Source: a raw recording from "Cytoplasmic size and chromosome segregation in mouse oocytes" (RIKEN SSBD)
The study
The authors artificially halve or double the cytoplasm of mouse oocytes, film them and controls through meiosis I, and ask whether cytoplasmic size affects the spindle, which has no centrosomes, and chromosome segregation.

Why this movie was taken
It is one of a collection of recordings made to compare oocytes of different cytoplasmic size. Whether this oocyte is halved, doubled or control was not recorded, nor was the stage at the first frame. Confocal. Left: fluorescence, maximum projection of 11 planes 4 µm apart; green (EGFP) is probably spindle microtubules and magenta (mCherry) probably chromosomes, both inferred because the archive names no markers. Right: transmitted light, middle plane only. 199 frames, about 5.02 min apart, 0 to 994.9 min; 21 are missing and black. Each panel covers 53 µm (0.119 µm per pixel), so a whole oocyte may not fit. Whole-field jumps are probably the microscope re-centring. Smoothed, gamma 0.8, fixed contrast per channel, bleaching uncorrected; a weak channel may show mostly background. The recording was not chosen for its content and may be uneventful.

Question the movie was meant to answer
How do the spindle and chromosomes behave over time in this oocyte, for comparison between oocytes of different cytoplasmic size?

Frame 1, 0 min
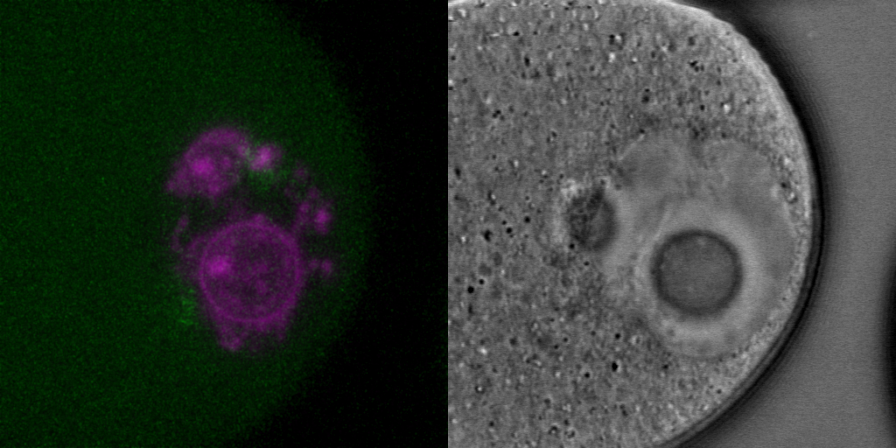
This is a mouse oocyte preparing for meiosis I, the division that separates homologous chromosomes and discards one set in a small polar body. Growing oocytes pause in prophase I inside a large nucleus, the germinal vesicle. When CDK1 is activated the envelope breaks down, and chromosomes and multiple acentriolar microtubule organising centres (MTOCs) together build a spindle without centrosomes, which actin then moves to the cortex. The experiment asks whether the amount of cytoplasm changes how well this works, since it sets the supply of spindle components and dilutes nuclear factors released at breakdown.

The oocyte here is at, or very close to, the end of prophase arrest. The germinal vesicle is still a smooth, granule-free zone, off-centre beneath the cortex, holding a nucleolus about 11 µm wide. Chromatin rings this nucleolus, with bright spots that are probably heterochromatin, resembling the surrounded-nucleolus state linked elsewhere to transcriptional silence and meiotic competence. A second chromatin mass may surround another nucleolus. The nucleus's uneven, soft outline could mean breakdown is starting, or reflect deformation. No spindle exists: the microtubule reporter is diffuse, with faint perinuclear foci, probably MTOCs. Cortical curvature suggests a cell roughly 60 µm across, compatible with halving, but the cropped view cannot settle this.

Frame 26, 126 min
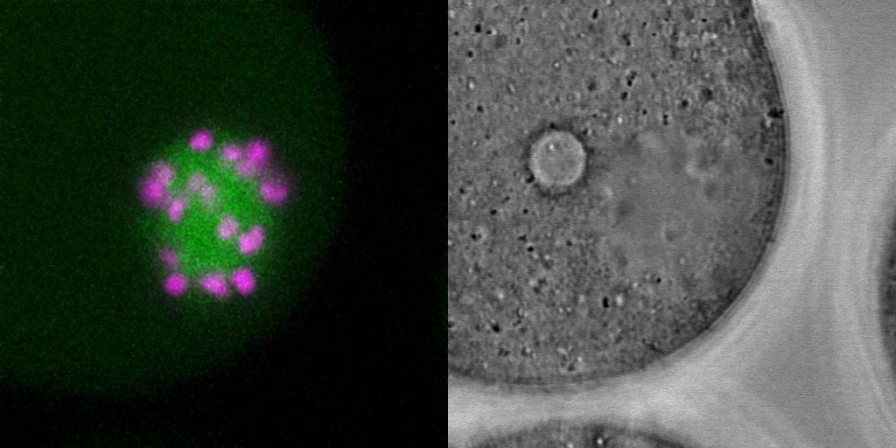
The oocyte has left prophase arrest and is now in prometaphase I, building a rounded spindle with no obvious poles. The nucleus and nucleolus are still sharp at 25 min and gone at 30 min, so breakdown takes no more than about 5 min and the soft outline in the first note probably reflected deformation. CDK1 activity is the likely trigger: it disassembles the envelope and nucleolus and drives condensation. At once the chromatin draws together into one tangled cluster, which keeps a small ring where the nucleolus was, while two or three microtubule foci, probably MTOCs, persist at its edges and begin to brighten by 40 min.

Microtubules spread among the chromosomes from about 50 min, and by 85 min they fill the space between compact, separate bodies, probably bivalents. In other mouse oocytes, Ran-GTP made around chromosomes activates MTOCs as major sites of this assembly (PMC7253481). By 126 min many bivalents lie around the surface of a microtubule mass about 18 by 14 µm, probably pushed outward as it grew. This may precede the "prometaphase belt" described elsewhere, but no clear equatorial band is visible. The spindle remains off-centre, where the nucleus was, in granule-poor cytoplasm.

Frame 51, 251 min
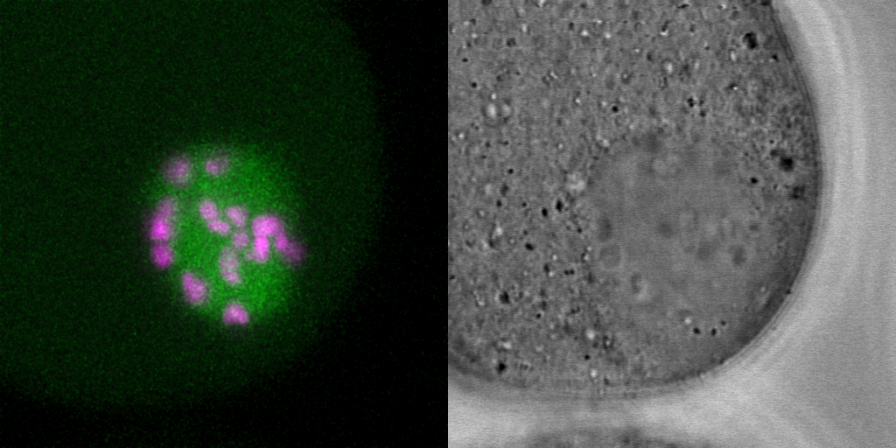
The oocyte spends these two hours in prometaphase I, enlarging its microtubule mass and rearranging the bivalents on it, still with no clear poles. The mass grows from about 18 by 14 to 22 by 16 µm, staying a blunt oval. It becomes most elongated at 211 min, about 22 by 15 µm, then shortens slightly by 231 min and lengthens again by 251 min. These changes are small, and turning of an oval spindle in the projection could explain them; they may equally be early attempts at two poles, since in other mouse oocytes the apolar mass makes several such attempts before a stable bipolar shape appears 3.4 ± 1.3 h after nuclear breakdown (PMC7253481).

The bivalents start out scattered over the surface. Between 211 and 251 min many come to lie in a crooked chain through the middle and a cluster on the cortex-facing side, leaving more of the microtubule mass free of chromosomes. This may be an early belt seen obliquely, probably driven by motors and lateral microtubule contacts, but outliers remain and no metaphase plate exists.

A spindle without poles about 3.7 h after breakdown is therefore not clearly abnormal. It stays in its granule-poor zone, about 14 µm from the cell centre, with no clear migration to the cortex.

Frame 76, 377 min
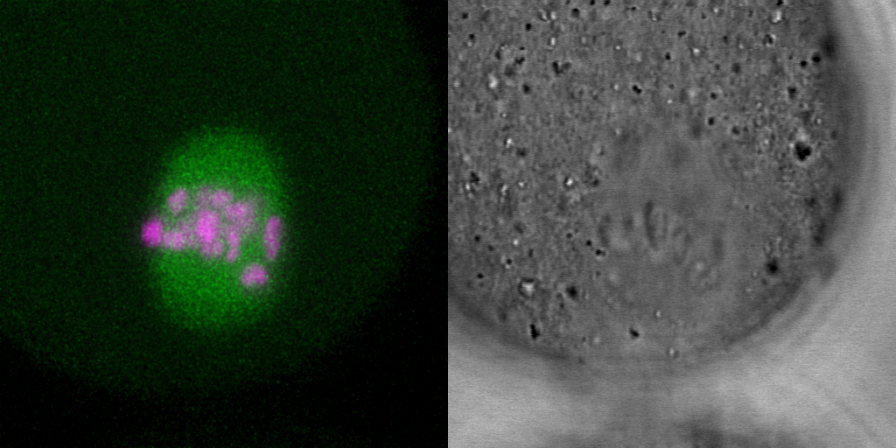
The oocyte turns its blunt oval of microtubules into a bipolar spindle, lets it shorten for a while, and spends the interval trying to align bivalents on it. Between 251 and 266 min the mass lengthens from about 22 to 25 µm and narrows to 15 µm, giving a barrel with broad, chromosome-poor ends about 4 h after nuclear breakdown. In other mouse oocytes, KIF11 (kinesin-5) drives this elongation by sliding antiparallel microtubules apart (PMC12457643). The barrel then becomes shorter and wider, about 21 by 17 µm at 322–327 min, before settling near 23 by 16 µm by 362–377 min. Tilting of the spindle could explain the short phase, but so could weak outward sliding while attachments are unstable.

Alignment falters over the same period. Bivalents form a rough belt at 271–281 min, with a pair of bodies, perhaps one stretched bivalent, far toward one pole. They spread along the axis by 291–312 min, then gather into a band about 9 µm deep by 377 min, one lagging poleward. Several are stretched along the spindle axis, suggesting kinetochore tension. The reshuffling probably reflects unstable attachments being corrected. This is late prometaphase, with no tight metaphase plate, homologue separation or clear migration to the cortex.

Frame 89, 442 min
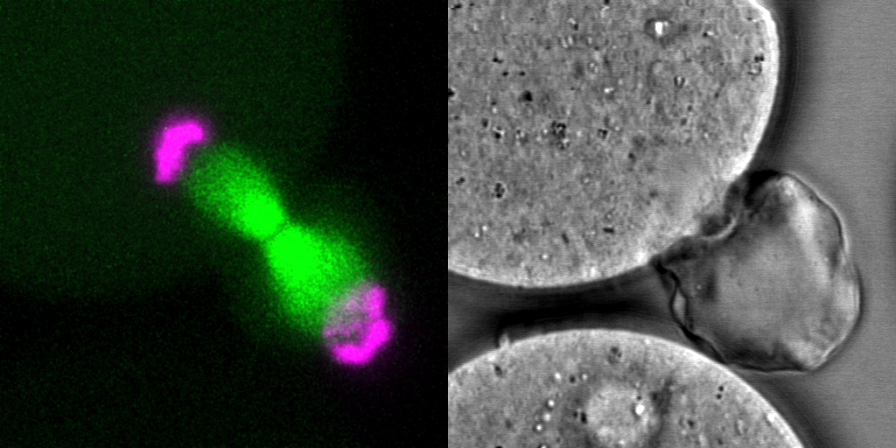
The oocyte completes alignment, separates its homologues and nearly finishes polar body extrusion. After 35 more minutes of gathering, the bivalents form a compact, slightly tilted metaphase plate about 6–7 µm deep at 412–417 min. By 422 min two sets lie about 18 µm apart, so anaphase began about 6.5 h after nuclear breakdown. The trigger is probably APC/C activation freeing separase to cleave arm cohesin.

The spindle does not approach the cortex before anaphase. Its axis instead comes into line with the cell radius, from about 30° off at 377 min to nearly radial by 407–417 min, with about 9 µm still between pole and membrane in projection; turning of the view could contribute. Anaphase elongation then drives the outer pole outward into a cortical bulge as folds gather around the spindle's middle, probably an actomyosin furrow. By 432 min it passes through a neck, and by 442 min the sets are about 30 µm apart. Midzone microtubules, faint at 422 min, are now pinched into dense bundles with a dark gap at the narrowest point, resembling a midbody whose packed overlap excludes the reporter.

One chromosome trails slightly at 422 min, but none remains in the midzone by 432 min. Equal segregation cannot be counted here. The polar body is large, over 20 µm across.

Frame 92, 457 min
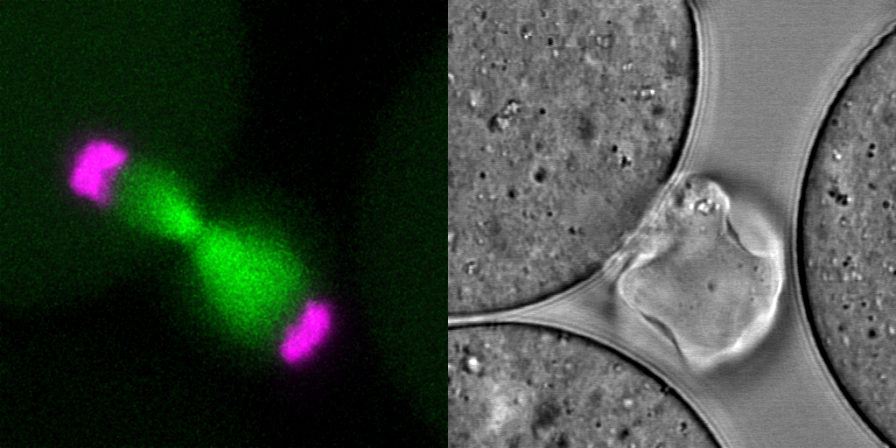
The oocyte is in telophase I: it has nearly stopped pulling its chromosome sets apart and is dismantling the spindle between them. The sets are about 31.5 µm apart at both 452 and 457 min, only slightly more than at 442 min, so the fast elongation of anaphase is over. Microtubule signal falls within 15 min, most clearly in the dense bundles flanking the neck. That is too fast for bleaching to be the likely main cause, and probably reflects depolymerisation and loosening of bundles.

The remnant becomes lopsided, a narrow cone in the oocyte and a broad fan in the polar body. The waist seems slightly thinner and its dark gap fainter, consistent with a maturing midbody, but microtubules still bridge it, so abscission is not evident.

The polar body's surface buckles into lobes, probably from cortical contractility. Its chromosome ring becomes a bar, likely turning edge-on. Both sets stay condensed without visible nuclei, as expected before meiosis II.

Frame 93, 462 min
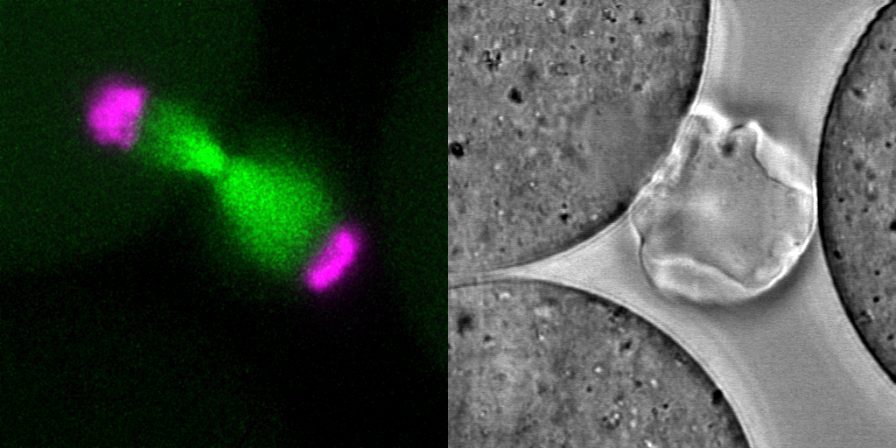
The oocyte stays in telophase I, with its two chromosome sets held apart and a still-bridged midzone, while the polar body reshapes its surface. The sets remain about 31 µm apart, which confirms that elongation has stopped. Microtubule signal has hardly changed, so the rapid loss seen up to 457 min has slowed, at least over these five minutes. The surviving bundles still converge on the waist, brightest on its oocyte side, with a faint gap where the midbody is probably maturing. Abscission is still not evident.

The polar body pulls in the large lobe beside the neck and becomes rounder, about 21 µm across. Clear, granule-poor pockets now lie between its granular cytoplasm and its outer membrane, most obviously along the outer edge. They resemble blebs, in which actomyosin pressure lifts membrane off a weakened cortex, though a shift in focal plane could contribute.

The oocyte's chromosomes look more compact, through clustering or turning, and neither set shows a nucleus.

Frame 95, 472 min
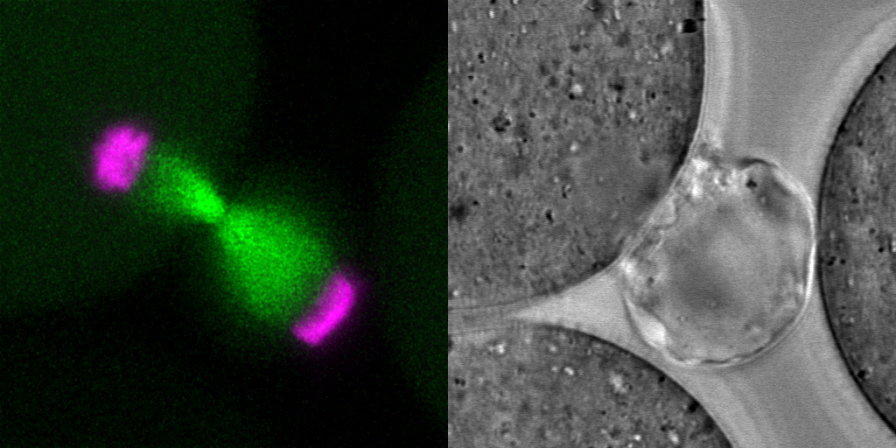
The oocyte remains in telophase I, and the main change is that its polar body settles into a rounder shape. The clear pockets along the polar body's outer edge shrink by 467 min, leaving an angular outline, and by 472 min granular cytoplasm almost fills a smooth contour about 22 µm across. This refilling fits the earlier bleb interpretation: actomyosin probably reassembled under the detached membrane and drew it back, although focus may still contribute. Small folds and pockets persist on the side facing the oocyte, where the cortex may still be remodelling around the neck.

The chromosome sets stay about 30–31 µm apart, so the spindle remnant is holding its length rather than elongating. Its microtubules thin slightly on the oocyte side and spread diffusely in the polar body, consistent with slow disassembly. They still converge on a narrow waist, so the two cells probably remain connected and abscission is not evident. Both chromosome sets stay condensed, with no sign of nuclei re-forming.

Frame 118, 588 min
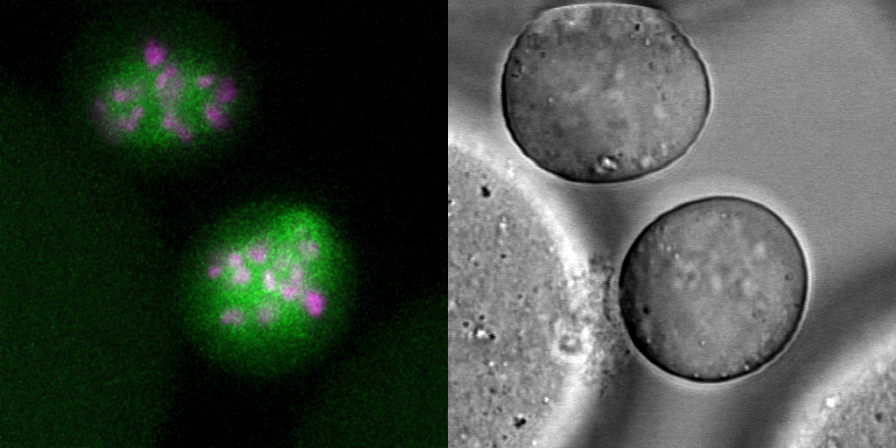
The oocyte goes straight into meiosis II, skipping interphase. The bridging microtubules thin by 492 min and are gone by 507 min, leaving only a short stub on the oocyte side, so the link to the polar body is probably severed or nearly so. Rising CDK1 activity likely keeps chromosomes condensed and rebuilds microtubules: the oocyte's set opens into a crescent, then spreads over a new microtubule mass at 507–513 min. By 528 min the spindle is already a long oval, in keeping with the fast bipolarisation of meiosis II in other mouse oocytes (PMC7253481). Its chromosomes tighten from a band about 10 µm deep to a metaphase-like plate about 5 µm deep between 548 and 563 min.

The large polar body enters the same state, probably because it inherited ample cytoplasm and cell-cycle factors. Its chromosomes form a ring at 507 min, then scatter through it as it elongates, and no plate forms.

A second rounded body with its own scattered chromosomes and microtubules comes into view from 553 min while the oocyte's polar body is still whole, so it did not arise by that polar body dividing; it is probably a neighbour's polar body. At 588 min the two lie close together, each about 21–24 µm across, with the oocyte's own polar body the one touching it. The oocyte's spindle fades at 573 min as the imaged volume shifts, and is then out of view.

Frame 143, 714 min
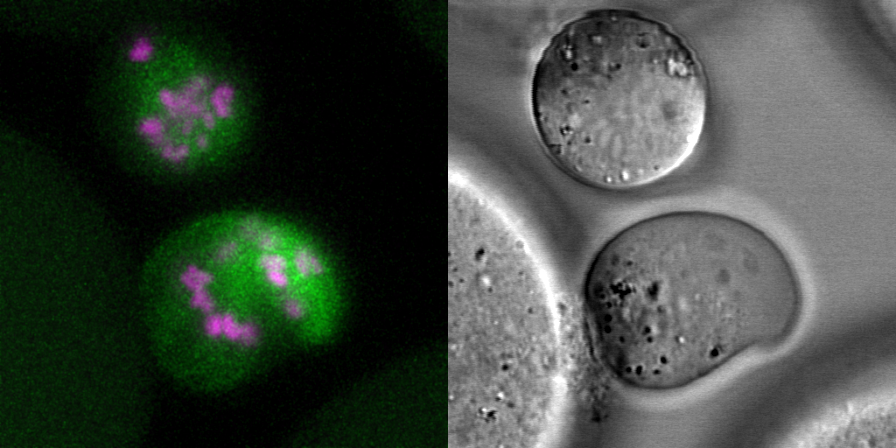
Both bodies remain condensed in an M-phase-like state: the farther one assembles a plate, while the one touching the oocyte becomes strongly polarised without one. In the latter the chromosomes split into two unequal groups: a small cluster has left the main microtubule mass by 608 min, and by 714 min a chain of chromosomes lies in the granular half while others remain in the microtubule-rich end. This drift over two hours, with reshuffling, contrasts with the oocyte's abrupt anaphase, so it probably reflects a weak spindle losing chromosomes.

Microtubules gather toward a pointed cortical tip as the body lengthens to about 25 µm and forms a smooth, granule-poor lobe with a one-sided notch. Microtubules may push the cortex, or Ran-GTP from nearby chromatin may polarise actomyosin, as in oocytes. No second cell has separated, so this is at most attempted cytokinesis.

The farther body lengthens between 633 and 643 min and shows most chromosomes in a rough band, with microtubules on both sides and one chromosome at each end. By 653 min it is round and the chromosomes form a rosette. This is probably the same bipolar spindle rolling to an end-on view, rather than a plate dispersing within ten minutes. By 704–714 min one end chromosome emerges again to the side. The oocyte's own spindle remains out of view.

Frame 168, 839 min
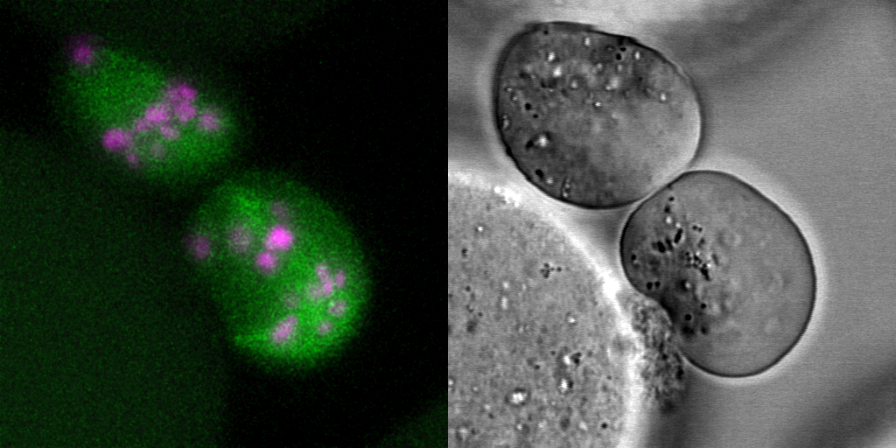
The farther body turns its spindle back into side view and keeps its metaphase-like plate. By 739 min most chromosomes again lie in a strip about 12 µm long across the lengthening body, with microtubules on both sides and one chromosome at each end. The return of the same layout supports a rolling spindle with a lasting plate. The band is tightest around 774–819 min, then loosens by 839 min, when the inner outlier has drawn close to it while the outer one stays put. Motors and unstable attachments probably drive this. The body reaches about 29 µm, then shortens; its spindle may push the cortex, or neighbours may squeeze it.

The body against the oocyte relaxes its notch by 729–734 min, so the furrow was transient, or turned out of view. Its chromosomes scatter, then form two loose groups by 839 min, but no plate. Microtubules stay concentrated beneath the cortex away from the oocyte, suggesting persistent polarity without an effective bipolar spindle.

Neither body shows anaphase or nuclei, fitting continued M-phase-like arrest. The oocyte's spindle remains out of view.

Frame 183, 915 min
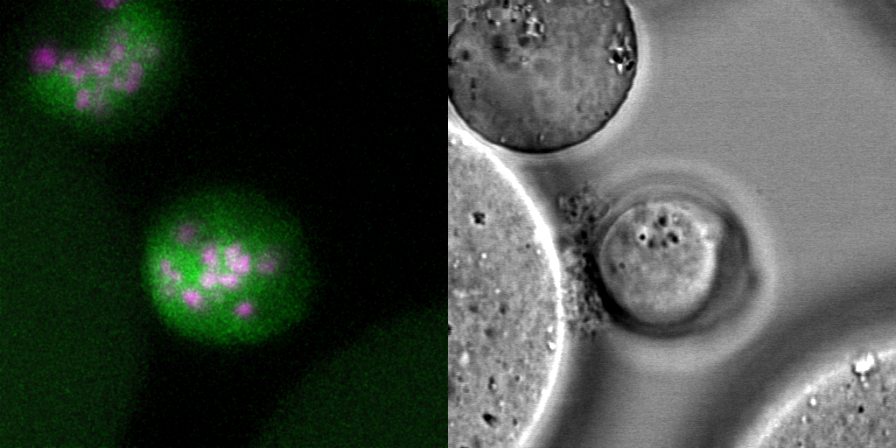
The body touching the oocyte briefly bends into a shallow-waisted shape, then probably rolls so that one lobe lies behind the other. At 864 min the waist dents both sides between its two chromosome groups, one of them an arc of slender chromosomes. Weak furrowing may therefore recur, although pressure from surrounding material could also dent it, and no second cell separates. By 904 min the middle plane cuts only a round profile about 14 µm wide inside a broader blurred outline, as expected if the long axis has tipped. Much of the apparent gathering into one cluster by 915 min is thus probably overlap in the projection, rather than congression to a plate.

The farther body looks rounder from 864 min, and its band opens into a loose, scattered arrangement. It may also be turning toward a face-on view, though real loss of alignment is possible. Chromosomes remain condensed in both bodies, without clear anaphase or nuclei, so the M-phase-like state persists.

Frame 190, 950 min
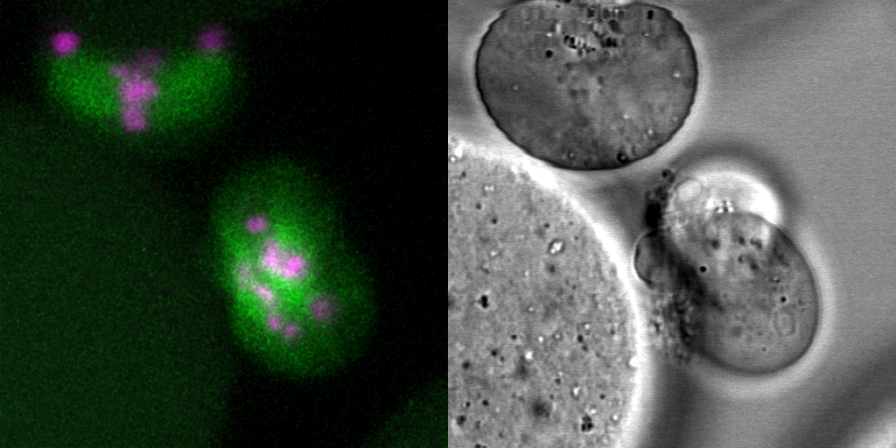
The farther body still holds its metaphase-like plate, and its loose appearance at 915 min was probably a face-on view rather than lost alignment. From 940 min its chromosomes again form a narrow strip, with microtubules on both sides and one chromosome about 10 µm away toward each end. The outline lengthens to about 26 µm as the strip sharpens, as expected if the whole body rolls its spindle back into the image plane, although some real congression may contribute. The persistent outliers suggest polar chromosomes that fail to congress.

The body against the oocyte also tips back, gradually from 935 min, exposing two overlapping rounded lobes with a shallow waist. This supports the rolled-lobe reading, but overlap hides whether a furrow is deep or complete. Its chromosomes spread into an irregular chain around central microtubules, with no plate. A small clear vesicle, perhaps a bleb, lies between this body and the oocyte.

Neither body shows anaphase or nuclei, so the M-phase-like state continues.

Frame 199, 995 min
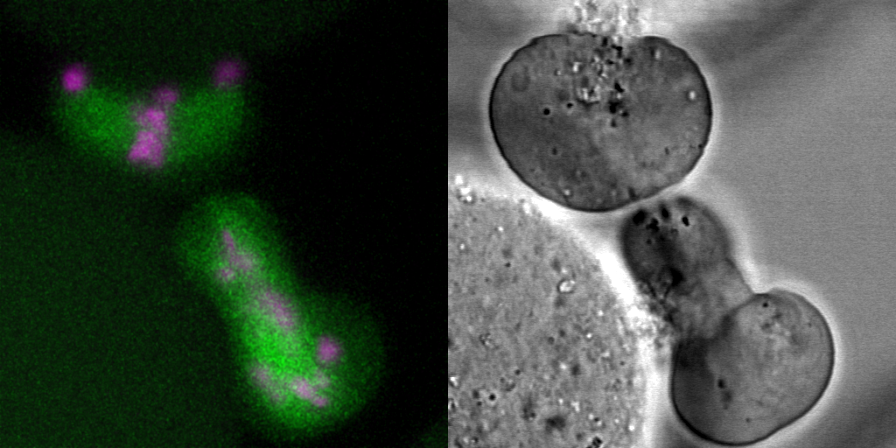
The body touching the oocyte appears to attempt a division without first sorting its chromosomes. As it tips into the focal plane, a small granular lobe and a large lobe separate into view by 955 min, joined through a middle bulge. Rolling explains this unveiling, but probably not the later change: from 980 to 995 min the joining segment becomes a longer neck about 10 µm wide, and the body reaches about 31 µm.

Its chromosomes string out along this axis, with a small group in the granular lobe, some in the neck and the rest in the microtubule-rich large lobe. Actomyosin contractility probably squeezes the neck, carrying chromosomes and microtubules through it. Anaphase would give two clean sets; early fragmentation is another possibility. The neck stays open as recording ends.

The farther body keeps its plate and both outliers, consistent with continued arrest. Its indented side rests against a second large, dimly labelled cell, supporting its origin as a neighbour's polar body.

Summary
A mouse oocyte must build a spindle without centrosomes, pair each homologue with opposite poles, and discard one set in a polar body. This oocyte dissolves its nucleus between 25 and 30 min, probably through CDK1, and by 85 min fills the chromosome cluster with microtubules. The mass stays a blunt oval until a barrel about 25 by 15 µm appears by 266 min; this shortens to about 21 µm near 325 min and recovers to 23 µm. Bivalents spread, regroup and form a plate by 412 min as the spindle axis comes to point at the cortex. Homologues are apart by 422 min, and the spindle elongates through a constricting neck until the sets lie about 30 µm apart at 442 min. The midzone then disassembles, and its bridge is gone by 507 min. The oocyte enters meiosis II without re-forming nuclei and has a metaphase-like plate by 548–563 min, then its spindle leaves view. Its polar body and a second, similar cell, probably a neighbour's polar body, stay condensed. The second holds a plate with stray chromosomes; the oocyte's own polar body remains disordered and is strongly constricted at 995 min.

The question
The movie answers partly. Meiosis I is followed from nuclear breakdown to telophase: slow bipolarisation (about 4 h, within the 3.4 ± 1.3 h reported for other mouse oocytes, PMC7253481), unstable alignment (291–377 min), a compact plate (412 min), then anaphase about 6.5 h after breakdown. One bivalent is off the band at 377 min and one chromosome trails at 422 min, but none remains in the midzone at 432 min, so no gross segregation failure is visible. Equal segregation cannot be counted. The effect of cytoplasmic size is not answered: the cell's outline fits a circle 58–62 µm across, compatible with halving, but its class is unrecorded and one oocyte cannot be a comparison. Later frames mainly show polar bodies.

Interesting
1. The farther body, which enters view already separate at 553 min, holds a plate between two microtubule masses with chromosomes at both ends (633–643, 739–839 and 940–995 min), turning end-on between. Small cytoplasm may support spindle assembly but not full congression. The plate is fairly certain and it did not bud from this oocyte's polar body; its parent and the cause of the stray chromosomes are not known. Test: track its lineage, label kinetochores and Mad2, and vary body volume.

2. The oocyte's polar body constricts while its chromosomes remain strung through the neck (980–995 min). Cortical contraction may be uncoupled from anaphase, or the body may be fragmenting. Narrowing is likely; the mechanism is a guess, and rolling complicates the view. Another oocyte of this set also makes a polar body that elongates with scattered, condensed chromosomes, so the disorder is not unique. Test: image membrane and myosin II, inhibit contractility, and add a separase sensor.

3. The spindle forms off-centre and turns to face the cortex rather than moving closer to it; anaphase elongation, from 23 to 31 µm within 5 min, begins the protrusion of a polar body over 20 µm wide (377–442 min). Late positioning might enlarge polar bodies, though projection and cropping limit confidence. Test: relate whole-cell 3D spindle position and angle to polar body volume across sizes, and perturb formin-2.

